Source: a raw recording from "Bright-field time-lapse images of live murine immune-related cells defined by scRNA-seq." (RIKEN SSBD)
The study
The depositors filmed single live mouse cells in bright field, then isolated each with an automated cell picker and assigned its type by single-cell RNA sequencing. One set covers three cell lines (T cell, leukemia, hematopoietic progenitor), the other primary blood CD4+ T, CD8+ T and B cells.

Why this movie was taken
It is one of many recordings pairing a cell's label-free images with its sequenced type, and was not chosen for any event. This cell was typed as leukemia cell line; the three lines were apparently imaged as a mixture (inferred from the file name). No treatment, stimulus or control is recorded; medium, temperature and substrate are unknown. Greyscale transmitted light, one focal plane, Nikon Ti2-E, 20x objective. There is no reporter: brightness is optical contrast and depends on focus. 30 frames, 1 min apart, 0 to 29 min. The field is a 32 x 32 µm crop, enlarged 4x (0.08 µm per pixel as shown), so fine detail is limited. The crop appears re-centred on the cell in each frame (inferred), so travel across the dish cannot be read. Any other cell in view is of unknown type.

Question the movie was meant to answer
What do the shape, outline and internal texture of this cell look like over 29 min, and do they change?

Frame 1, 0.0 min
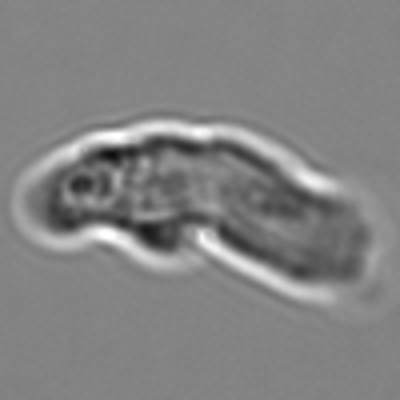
This is a single live mouse leukemia-line cell, and its shape is set by an actin-myosin cortex under the membrane, by its grip on the substrate and by the bulk of its nucleus. Leukocyte-type cells in suspension are usually round. When they polarize, actin polymerization typically pushes out a front while myosin II contracts the sides and rear, and vesicles and the centrosome often sit behind the nucleus. With no stimulus recorded, the movie asks how stable this cell's form and texture are on its own.

The cell is already strongly polarized, stretched to roughly 29 µm long and about 8 µm wide and bent along its length, so its cortex is probably under active, uneven tension. One end is crowded with granules and round, ringed bodies, probably vesicles, vacuoles or lipid droplets. The other half is smoother and ends in a broad, low-contrast edge, as expected if it is thinner there, perhaps a spreading lamella. A blunt bulge projects from the concave flank beside a sharp notch, and could be a bleb or a side protrusion. The smooth end may be the front and the granular end the rear, but one frame cannot show direction. No nuclear boundary is clear, and a second overlapping cell cannot be fully excluded.

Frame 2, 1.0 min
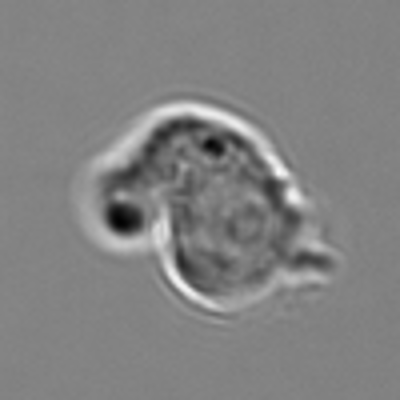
The cell has collapsed its elongated form within one minute, drawing its length in from about 29 to 20 µm and gathering most of its bulk into a rounded body. Such a fast change fits myosin-driven cortical contraction together with loss of grip at an end, rather than slow growth or remodelling; a roughly constant volume would make the body thicker.

The broad, smooth end is gone, and a narrow stub about 4 µm long projects from that side, probably a retracting remnant or a small tail. This weakens the earlier guess that the smooth end was a stable front. On the opposite side, the cell keeps a bent lobe set off by a deep notch, now carrying a dark, rounded knob about 3 µm across, possibly a bleb or a thick tip out of focus. The paired ringed bodies are no longer recognizable; a compact dark granule lies under the convex cortex, but one-minute sampling cannot show whether it is one of them. Rotation of the cell may contribute too.

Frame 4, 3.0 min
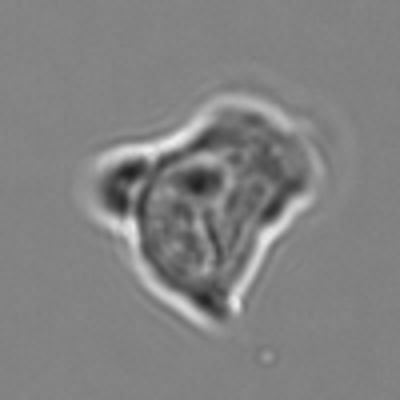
The cell keeps reshaping instead of settling into a round form, so the collapse was one step in an ongoing cycle of contraction and protrusion. Within a minute the deep notch opened and the knobbed lobe broadened into a blunt cap on a lemon-shaped body, with the stub still drawn out opposite. A minute later the cell is three-cornered, about 19 µm each way: a small lobe behind a constricted neck, a broad, low-contrast lobe and a pointed tip. A faint border lies about 3 µm beyond the broad lobe, on the far side of the cell from the small lobe, and is probably the rim of a thin, actin-supported sheet. Local actin-driven protrusion alongside cortical contraction would produce this, though rolling probably adds to it. The tip may be the old stub swung around, perhaps a tethered tail.

The dark body probably persists, now deeper inside and blurred, so its larger size may be defocus. New curved lines cross the interior, and an arc closes off the small lobe; these could be a folded nuclear edge or overlapping membrane. The lobe's brief merging with the body favours one cell, without proving it.

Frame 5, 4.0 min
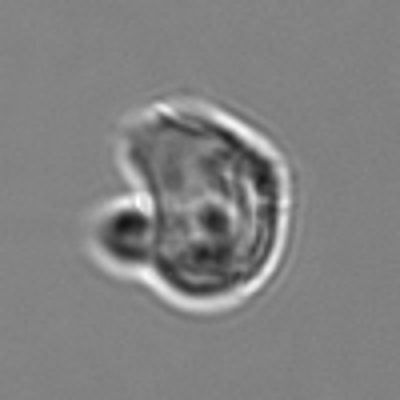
The cell pulls in its points and becomes more compact, about 16 µm across and 17 µm long, while still pushing out elsewhere. The pointed tip is gone and the opposite margin is now smoothly convex, so the tip was probably a short-lived drawn-out process rather than a stable tether. A blunt, low-contrast lobe now extends beside the small lobe, across a deepened notch. It could be a new thin protrusion, or the earlier broad lobe carried round by rotation; the small lobe's shift in the same sense allows some turning.

The small lobe, about 4 to 5 µm wide, persists behind its constriction, making a brief bleb less likely and a sustained lobe or uropod-like knob more plausible. The body's edge runs unbroken across its base, so an attached fragment or small cell remains possible. Curved lines now crowd beneath the convex cortex, perhaps folded membrane or nuclear edge. A compact dark body remains inside, probably the earlier one in sharper focus.

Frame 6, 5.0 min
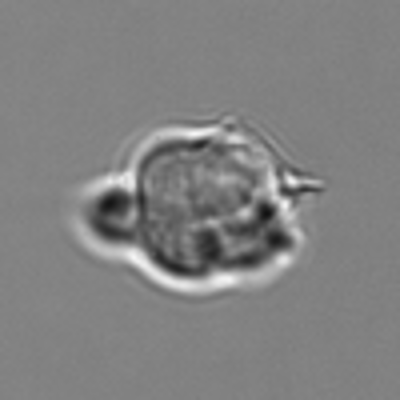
The cell rounds up its main body to about 13 to 14 µm across while its surface becomes active on the far side from the small lobe. The broad lobe beside the notch has gone and the cortex there is now smoothly curved, so that lobe was a transient protrusion or was turned out of view. The formerly smooth opposite margin is now uneven, with a thin spike about 4 µm long, a tiny knob and a faint line between them. These could be filopodia ribbing a thin membrane sheet, or retraction fibres left as the edge withdraws; re-centring hides which.

Inside, a finely grained region fills much of the body next to the small lobe, probably the nucleus, while dark granules gather beyond its curved edge. Rotation or refocusing may have exposed this arrangement. The curved lines under the cortex have vanished, favouring transient membrane folds over a stable nuclear edge. The small lobe persists, still separated by an unbroken body edge, so an attached fragment or small cell stays open.

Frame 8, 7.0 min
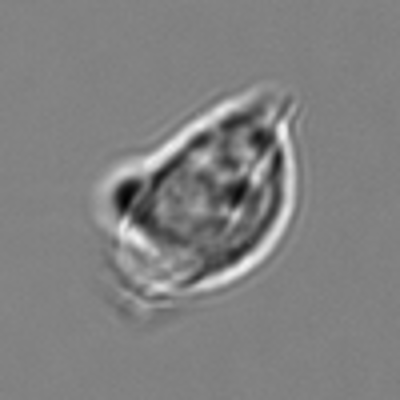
The cell abandons its rounding and re-polarizes, so the compact state at 5 min was only a pause. It first flattened along one side into a dome about 17 µm across, with a spike of roughly 3 µm on the curved side, then within a minute drew out into a teardrop about 21 µm long and 12 µm wide. Actin-driven spreading at one end with cortical contraction elsewhere could do this, though turning may contribute.

The broad end now carries a low-contrast, wrinkled zone with faint folds beyond its margin, probably a thin, ruffling lamella. The opposite end tapers to a point with a fine process of 2 to 3 µm. Dark granules lie between the finely textured region, probably the nucleus, and this taper, as in many polarized leukocytes, where they trail the nucleus. The taper could therefore be a rear, but re-centring hides travel.

The small lobe persists as a dark knob partly overlapped by the body, only about 50° round from the wrinkled zone. That is closer than expected for a uropod and its front, but in three other cells typed as this line a similar knob is the lasting pole and often lies opposite ruffled margins. The knob therefore competes with the taper as the rear, and neither can be chosen here.

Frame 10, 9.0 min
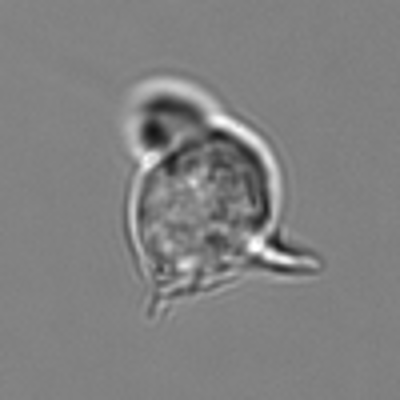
The cell pushes out a large lobe and loses it again within two minutes, so the polarity at 7 min did not hold. By 8 min the tapered end had rounded up and the broad end had swollen into a smooth lobe about 8 to 9 µm wide, joined to the body by a waist and stretching the cell to about 23 µm. Its evenly curved edge and granule-poor interior suggest a bleb-like or blunt pseudopod, with cytoplasm driven forward by cortical contraction, in place of the wrinkled sheet seen a minute earlier.

A minute later the body is about 12 to 13 µm across. One blurred cap remains, with the dark knob at its side, possibly the shortened lobe carried round by rotation. Opposite, the cell has a wrinkled margin with fine fibres and a process about 5 µm long, which could be new or the old tail.

At 8 min the knob's grey interior ran into the waist, favouring part of this cell over an attached fragment. In both frames a very faint line runs straight outward from the knob, probably an out-of-focus membrane tether or retraction fibre, as expected of a raised, trailing uropod. Other cells typed as this line trail similar lines from such knobs. The arc at its base may be a nuclear border. The sharp granule seen then is no longer identifiable, perhaps through defocus.

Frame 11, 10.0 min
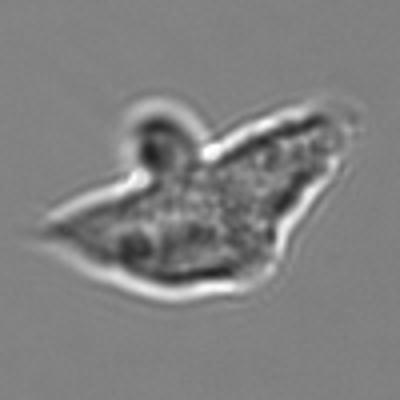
The cell breaks out of its rounded state within a minute, stretching from a body about 12 to 13 µm across to roughly 26 µm from end to end, the third marked elongation in ten minutes. It extends two opposed arms: a broad one about 6 µm wide that carries granules and ends in a faint, frilled margin, probably a thin ruffling front, and a smoother taper ending in a fine point, perhaps a rear or an adhesion being pulled. Actin-driven spreading with tension between two gripped ends would explain this, but re-centring hides travel. The wrinkled margin and 5 µm process are gone, absorbed or turned out of view.

The knob keeps its orientation, so in-plane rotation alone is unlikely to explain the arms. The arc across its base has disappeared and its interior now merges with the body, further favouring one cell. The arc was therefore no fixed partition, though a nuclear edge that moved away remains possible. A dark body about 3 µm across near the taper may be the earlier granule, defocused.

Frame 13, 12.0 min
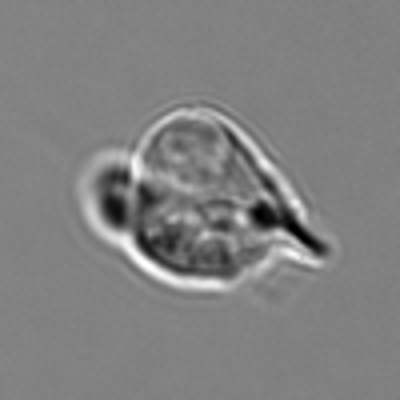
The cell gives up its two-armed form as quickly as it made it, so the 10 min stretch was another brief excursion. Within a minute, both arms shortened into a compact body about 17 µm long, leaving spikes of roughly 3 µm at opposite ends. Myosin-driven contraction with release of adhesions would do this.

A minute later the cell is about 14 µm across, with one tapered stalk extending about 4 µm. The stalk may be one of those spikes, thickened and swung around, and could be a retracting tail. A dense body about 2 µm wide sits at its base, with a faint membrane fold beside it.

The interior has sorted: a finely mottled, rounded region, probably the nucleus, lies opposite the granules and ringed vesicles, though turning or focus may contribute. The knob's interior was open to the body at 11 min, but an edge crosses its base again now. This reappearance fits the rounded body overlapping its own lobe, or a neck tightening, better than a permanent partition.

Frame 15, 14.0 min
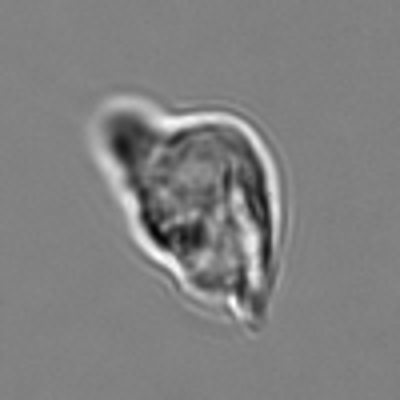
The cell completes another contraction and re-extends, so its shape cycle continues. By 13 min the stalk had shrunk to a blurred, roughly 2 to 3 µm remnant and the body had rounded to about 13 µm, while the knob flattened to a narrow cap. This supports reading the stalk as retracting. A minute later the cell is about 23 µm long, running from a swollen knob to a new split point opposite. Long folds converge on that point along the convex flank, as expected if cortex and membrane are pulled taut toward a gripped or contracting end.

The knob's interior again opens into the body, and no edge crosses its base. It thus changes size with the cell, further favouring a lobe of this cell, persistently out of focus and so perhaps raised off the substrate.

The separation of probable nucleus from granules was lost at 13 min and partly returned, with dark granules on one flank, so cell turning or focus probably shapes it. The dense body at the stalk's base cannot be followed with confidence.

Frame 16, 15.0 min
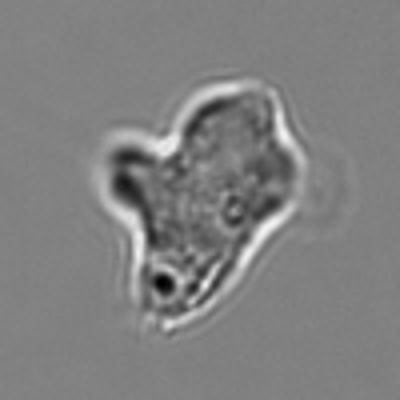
The cell spreads sideways and forward while keeping its narrow end, so the 14 min extension changes form rather than collapsing. It is now about 21 µm long and 16 µm across. A new rounded lobe about 8 µm wide pushes out opposite the taper, and a smaller bulge forms on the formerly taut convex flank. Actin-driven protrusion or cortical contraction forcing cytoplasm outward could make them. A very faint border about 3 to 4 µm beyond the bulge may be a thin membrane sheet.

The taper remains split, and shorter folds still converge on it, so it is plausibly a rear or gripped end, though direction of travel is hidden. A dense body about 2 µm wide now sits there, and a ringed vesicle or vacuole lies deeper inside; neither can be matched securely to earlier ones. The knob has shortened and broadened, and its interior joins the body without an intervening edge, strengthening the one-cell reading. Fine texture fills most of the cell, perhaps because it flattened, leaving no clear nuclear boundary.

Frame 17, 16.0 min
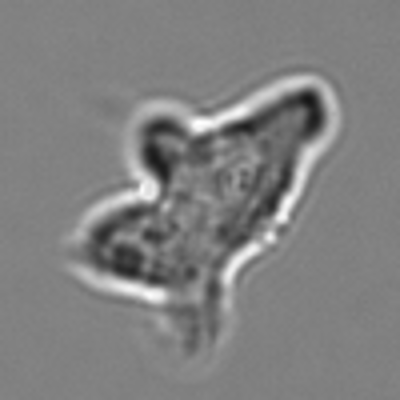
The cell extends along several fronts at once, reaching about 25 µm between its farthest tips, so the 15 min spreading leads to a branched, multi-lobed form rather than rounding up. The knob and the granule-rich end both shift about 35° in the same sense, and the opposite lobe about 20°, so the cell has probably turned in plane while also deforming. The broad lobe has narrowed into a blunt arm about 4 to 5 µm wide, and the side bulge has flattened into a flank with small beads.

A faint, streaked fan about 7 µm long emerges beside the granular end, probably a thin, ruffling or folded sheet. It lies too far round to be simply the faint 15 min border carried by that turn. Simultaneous outgrowths suggest actin-driven protrusion at competing sites without one stable front.

The notch between knob and granular end has deepened, while the knob's interior still joins the body. A faint blurred streak again lies just outside the knob, probably the raised tether or fibre seen at 8 to 9 min. A blurred dark body in the granular end may be the earlier dense body, defocused; the ringed vesicle is no longer clear.

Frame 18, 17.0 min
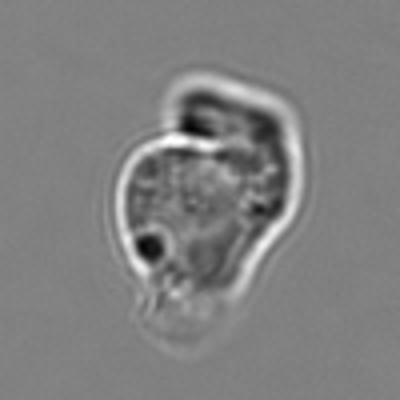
The cell collapses its branched form within a minute, drawing the granule-rich end and blunt arm into a body about 14 to 15 µm wide, but keeps one thin protrusion. The faint fan persists in the same place and broadens to about 8 to 9 µm, with a smooth outer border and folds near its base. It is probably a thin actin-supported lamella that stays spread while the cortex contracts elsewhere, though a sheet stretched by retraction is possible.

Opposite it sits a raised-looking cap about 9 µm wide, probably the knob joined with the shortened arm. An edge crosses only part of its base, where the notch was, and the rest opens into the body. This fits the rounded shoulder overlapping a lobe of the same cell. With the fan opposite, the uropod idea regains some support, but travel remains hidden.

A sharp, dark body about 2.3 µm wide beside the fan is probably the blurred one seen at 16 min, now in focus. Fine mottling fills the centre, without a clear nuclear boundary.

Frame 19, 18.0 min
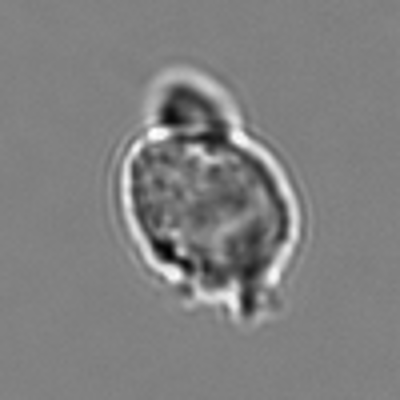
The cell carries its contraction through to the fan, so the thin sheet outlasted the 17 min collapse by no more than a minute. In place of the smooth-bordered fan is a ragged margin with small beads and a stub about 3 µm long, consistent with a lamella that lost its spread and crumpled as the cortex pulled it in, though folding out of focus could contribute. My earlier idea that it stays spread during contraction therefore held only briefly.

The body is now a smooth oval about 12 by 14 µm, and the cap opposite has narrowed to about 6 µm. The cortex has rounded on both sides of its base, leaving two notched shoulders with a dark band and a faint line between them. With no continuous bright edge across this neck, the cap still looks like a lobe of this cell, perhaps squeezed by the contracting cortex.

The round dark body is replaced by an irregular streak beneath the cortex near the ragged margin, possibly the same body deformed, turned or joined by granules. A diagonal line inside persists, perhaps a nuclear border or fold.

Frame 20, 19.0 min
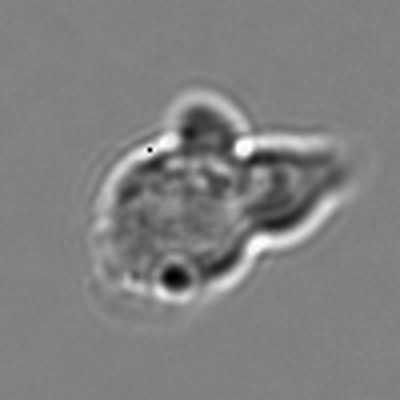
The cell ends its rounding by pushing a wedge-shaped arm from the previously smooth flank next to the cap, again reaching about 23 µm across. The arm is about 8 µm long and wide at its base, with notches on both sides and a tip that fades out, probably because it thins there. Contraction squeezing cytoplasm through a yielding patch of cortex, followed by actin-driven extension, could build it within a minute; stretching from a gripped tip is an alternative. Curved lines nested inside the arm may be folded membrane or a displaced nuclear edge.

The ragged margin has smoothed, and a faint arc now lies about 2 to 3 µm beyond it, probably a thin sheet spreading again. If so, the lamella's loss at 18 min was temporary. Beside it sits a sharp round body about 2.5 µm wide, much like that at 17 min, so the intervening streak was probably the same body turned or defocused. The cap persists with an open base, still fitting a lobe of this cell.

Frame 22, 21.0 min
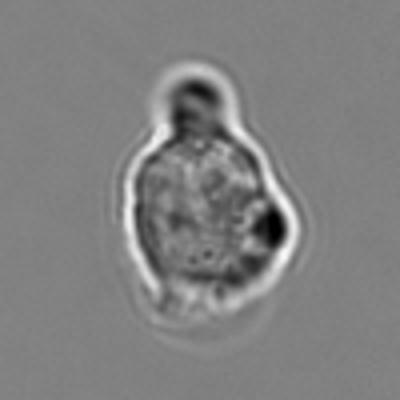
The cell withdraws its wedge-shaped arm completely within a minute and returns to a simpler, two-ended form. By 20 min the body was a rounded oval about 13 to 14 µm wide, so the arm was another brief protrusion, probably pulled in by cortical contraction. A sharp line about 5 µm long then ran inward from the ragged margin and had vanished by 21 min, fitting slack membrane folding during retraction and smoothing out again.

The cap lengthens into a knob projecting about 5 µm. Its outline now flows smoothly into the body and its base is open, strengthening the one-cell reading. Opposite it, the faint arc widens to about 9 to 11 µm, probably a persistent thin sheet. This arrangement favours a lamella–uropod axis, though travel remains hidden.

The round dark body stays sharp at 20 min; a larger, angular one then sits beneath a bulging flank. It is probably the same inclusion carried about 5 µm by internal flow or cell turning, but a different body or defocus is possible.

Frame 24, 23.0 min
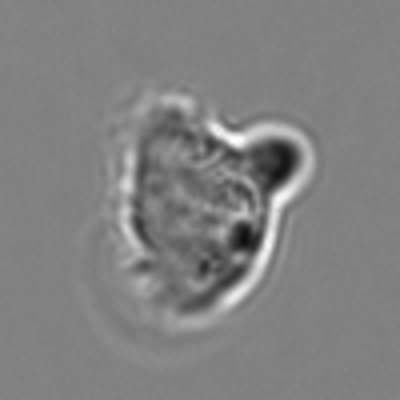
The cell contracts briefly and then spreads again, this time mainly on the sides away from the knob. At 22 min the body was a smooth oval about 13 µm wide and the knob projected only about 3 µm, while the thin sheet opposite had narrowed to a very faint rim about 2 µm beyond the margin. A minute later the body is about 18 µm long, and the rim lies about 4 µm beyond it along an arc of roughly 14 µm. The sheet thus probably narrows as the cortex contracts and widens again afterwards, without being lost between. A new ragged end and beaded flank suggest that this margin is thinning and ruffling too.

The knob has swung about 60° since 21 min and the sheet has turned the same way, staying opposite. The dark inclusion shifts less, so the cell deforms as well as turns. A dark crease at the knob's base opens again by 23 min, fitting a flexible neck of one cell. Curved lines beside it may be membrane folds or a nuclear edge.

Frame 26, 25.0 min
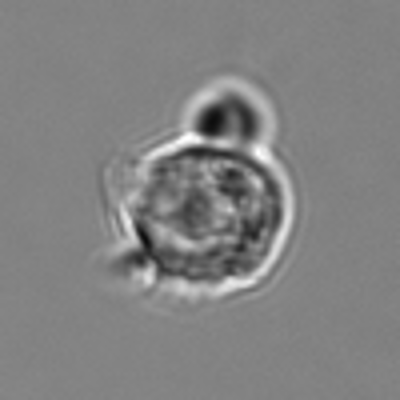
The cell runs through another reshape-and-round cycle, and a second thin sheet appears beside the knob on the way. By 24 min the broad, smooth-rimmed sheet opposite the knob had given way to a ragged fringe with a spike of roughly 3 µm. A textured, sharp-bordered fan, about 4 by 8 µm, now flared beside the knob. The knob had turned only slightly, so this is probably a new lamella rather than the old sheet carried round. Sheets therefore usually lie opposite the knob but are not confined there, and the lamella–uropod axis is loose.

A minute later the fan is gone and the body has contracted to about 12 µm. On the far side, a faint sheet and a blurred stub may be what remains of the spiked margin. The knob has swung about 30° and projects 5 µm. An edge crosses its base again, probably the rounded body overlapping its lobe, though an attached fragment is not excluded.

The dark inclusion, probably still visible in the bulging flank at 24 min, is no longer identifiable. A pale arc now separates mottled regions, perhaps a nuclear border or fold.

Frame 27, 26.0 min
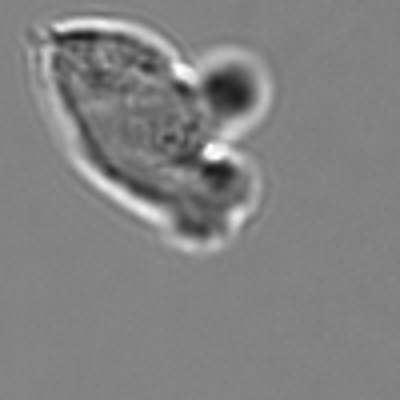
The cell breaks out of its rounded state again, stretching within a minute from a body about 12 µm across to roughly 23 to 24 µm. One end tapers to a sharp corner with a tiny process. The other has swollen into a blunt lobe about 7 to 8 µm wide beside the knob, across a deep notch. Its blurred, mostly granule-poor interior suggests cortical contraction drove cytoplasm into a thick lobe, perhaps raised, though actin-driven protrusion could contribute. The taut flanks toward the taper fit a gripped or contracting end.

The edge across the knob's base has gone, leaving bright notches on either side, so overlap by the rounded body still explains it best. The pale internal arc has also vanished, favouring a transient fold, though turning could hide a nuclear border. A dark patch beneath the new notch may be the lost inclusion or just defocus.

The cell sits about 7 µm off-centre because the new lobe, not the whole cell, lies at the crop's middle, much as one part of a pinched cell did at 8 and 11 min. The offset probably reflects how the crop was placed and is no evidence of travel.

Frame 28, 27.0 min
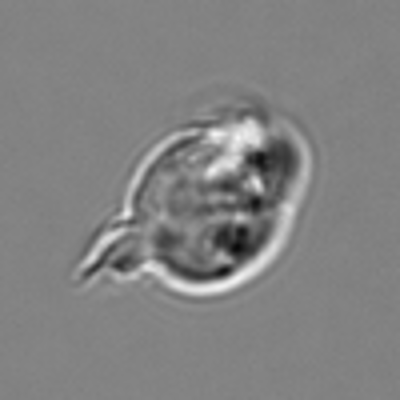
The cell contracts out of its 26 min stretch within a minute, drawing its bulk into a rounded body about 13 by 16 µm while leaving one narrow process about 5 µm long. The blunt lobe has been absorbed, as expected if its cytoplasm returned when the cortex pulled in elsewhere. The process has a sharp spike and a small, irregular side lobe, fitting a retracting tail. It may be the old taper, but it lies about 75° round from it while the probable knob has shifted only about 20°, so it swung independently or is new.

The knob now looks like a low, blurred cap, opposite the process. Bright, broken streaks cross its base, probably membrane crumpled at the neck or overlapping lobe and body, though a nuclear fold is possible. A faint arc beside it, about 2 µm beyond the margin, may be a thin sheet.

A dark cluster about 3 µm wide lies beneath the convex cortex, perhaps granules gathered around the earlier inclusion, but its identity is uncertain.

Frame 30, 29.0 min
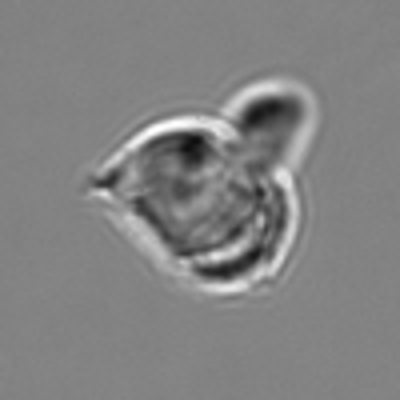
The cell goes through one more stretch and contraction, and the recording ends with its shape still changing. By 28 min it was a pear about 23 µm long, with the knob drawn into a blunt end that ran smoothly into the body. Opposite, a faint fan, probably a thin lamella, spread 3 to 4 µm where the narrow process had been. This continuity is among the strongest evidence for one cell.

A minute later the fan is gone, leaving a short pointed tip, and the body is about 14 by 17 µm. The knob projects about 6 µm through an open neck, as if contraction squeezed cytoplasm into it, and a very faint line again leads straight outward from it, probably a raised tether. A curved band now lies 2 to 3 µm inside the far margin, perhaps a nuclear border around the mottled region or a membrane fold. The dark inclusion, sharp beside the fan, is probably the blurred one now under the cortex.

Over 29 min, outline and texture changed repeatedly, yet the knob persisted, drifting about 135° round the cell, and thin sheets and spikes formed mostly on the far side from it. The cell thus kept a loose polarity, with the knob its probable uropod, although travel was never visible.

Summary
The cell probably changes shape through actin-driven protrusion, actomyosin contraction of its cortex and changing grip on the substrate, though none of these was measured. It began about 29 µm long at 0 min, shortened to 20 µm by 1 min, and had a body only about 13 to 14 µm wide by 5 min. It then alternated irregularly between rounded and extended states. It stretched at 7 to 8, 10 and 14 min, became multi-lobed at 15 to 16 min, made a brief arm at 19 min, and stretched again at 26 and 28 min, often contracting within a minute or two. Its projected area was smallest when rounded, about 175 µm² at 13 min, and near 270 to 290 µm² when extended at 0 and 16 min. A blunt knob recurred throughout and drifted about 135° round the cell; its interior often ran openly into the body, and a very faint line sometimes led outward from it. Thin sheets, probably lamellae, appeared at 3, 7, 15 to 17, 19 to 25 and 28 min, mostly on the far side from the knob; those at 7 and 24 min flared near it. The cell therefore kept a loose knob-to-sheet polarity. Granules and the mottled region, probably the nucleus, rearranged repeatedly, partly through turning and focus.

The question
The movie answers the question clearly for outline and partly for internal texture. The cell's shape is highly changeable: elongated at 0 min, a teardrop at 7 min, multi-lobed at 15 min, and a rounded body with a knob at 21 and 29 min. Its margin varies between smooth cortex, spikes, folds and thin sheets. Its interior is finely mottled, with dark granules and, at 0 and 15 min, ringed vesicles or vacuoles. This texture changes too, but one focal plane cannot separate reorganization from turning or defocus. Nuclear borders, volume and direction of travel stay unresolved. Three other cells typed as this leukemia line also carried a knob and changed length between about 15 and 33 µm, whereas one T-line and one progenitor-line cell stayed nearly round at 13 to 16 µm. Knob and shape changes may thus be typical of the line, but so few cells cannot establish a marker.

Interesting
1. The knob outlasts every other protrusion, although its identity is less secure when it joins an arm at 16 to 17 min. It is probably a uropod, raised and sometimes trailing a membrane tether or retraction fibre; a stabilized bleb or attached fragment is less likely. In polarized leukocytes, ezrin-family proteins gathered at the rear help form the uropod and hold back pseudopods elsewhere (PMC7073024), which would fit sheets forming mainly opposite. Confidence is high that it belongs to this cell and moderate for uropod. A membrane dye, z-stacks, labelled ezrin and myosin II, and uncropped tracks showing that it trails would test this.

2. The cell repeatedly stretches and contracts without a recorded stimulus, possibly because a rear held by its tether fails to let go, or because of an excitable actomyosin cortex or unstable adhesion. Confidence is high for repetition but low for mechanism or true rhythm, because events are barely sampled at 1 min. Imaging every few seconds with myosin II or Arp2/3 inhibitors, on adhesive and non-adhesive surfaces, would separate these.

3. A dark body about 2 to 2.5 µm wide recurs, often near a thin or ragged margin (17, 19, 28 min). It could be a lipid droplet, lysosome or engulfed debris. Confidence that it is one body is low to moderate. Small dark bodies also lie under the cortex of the T-line and progenitor-line cells, so it is unlikely to be special to this line. BODIPY and LysoTracker with z-stacks would identify and track it.

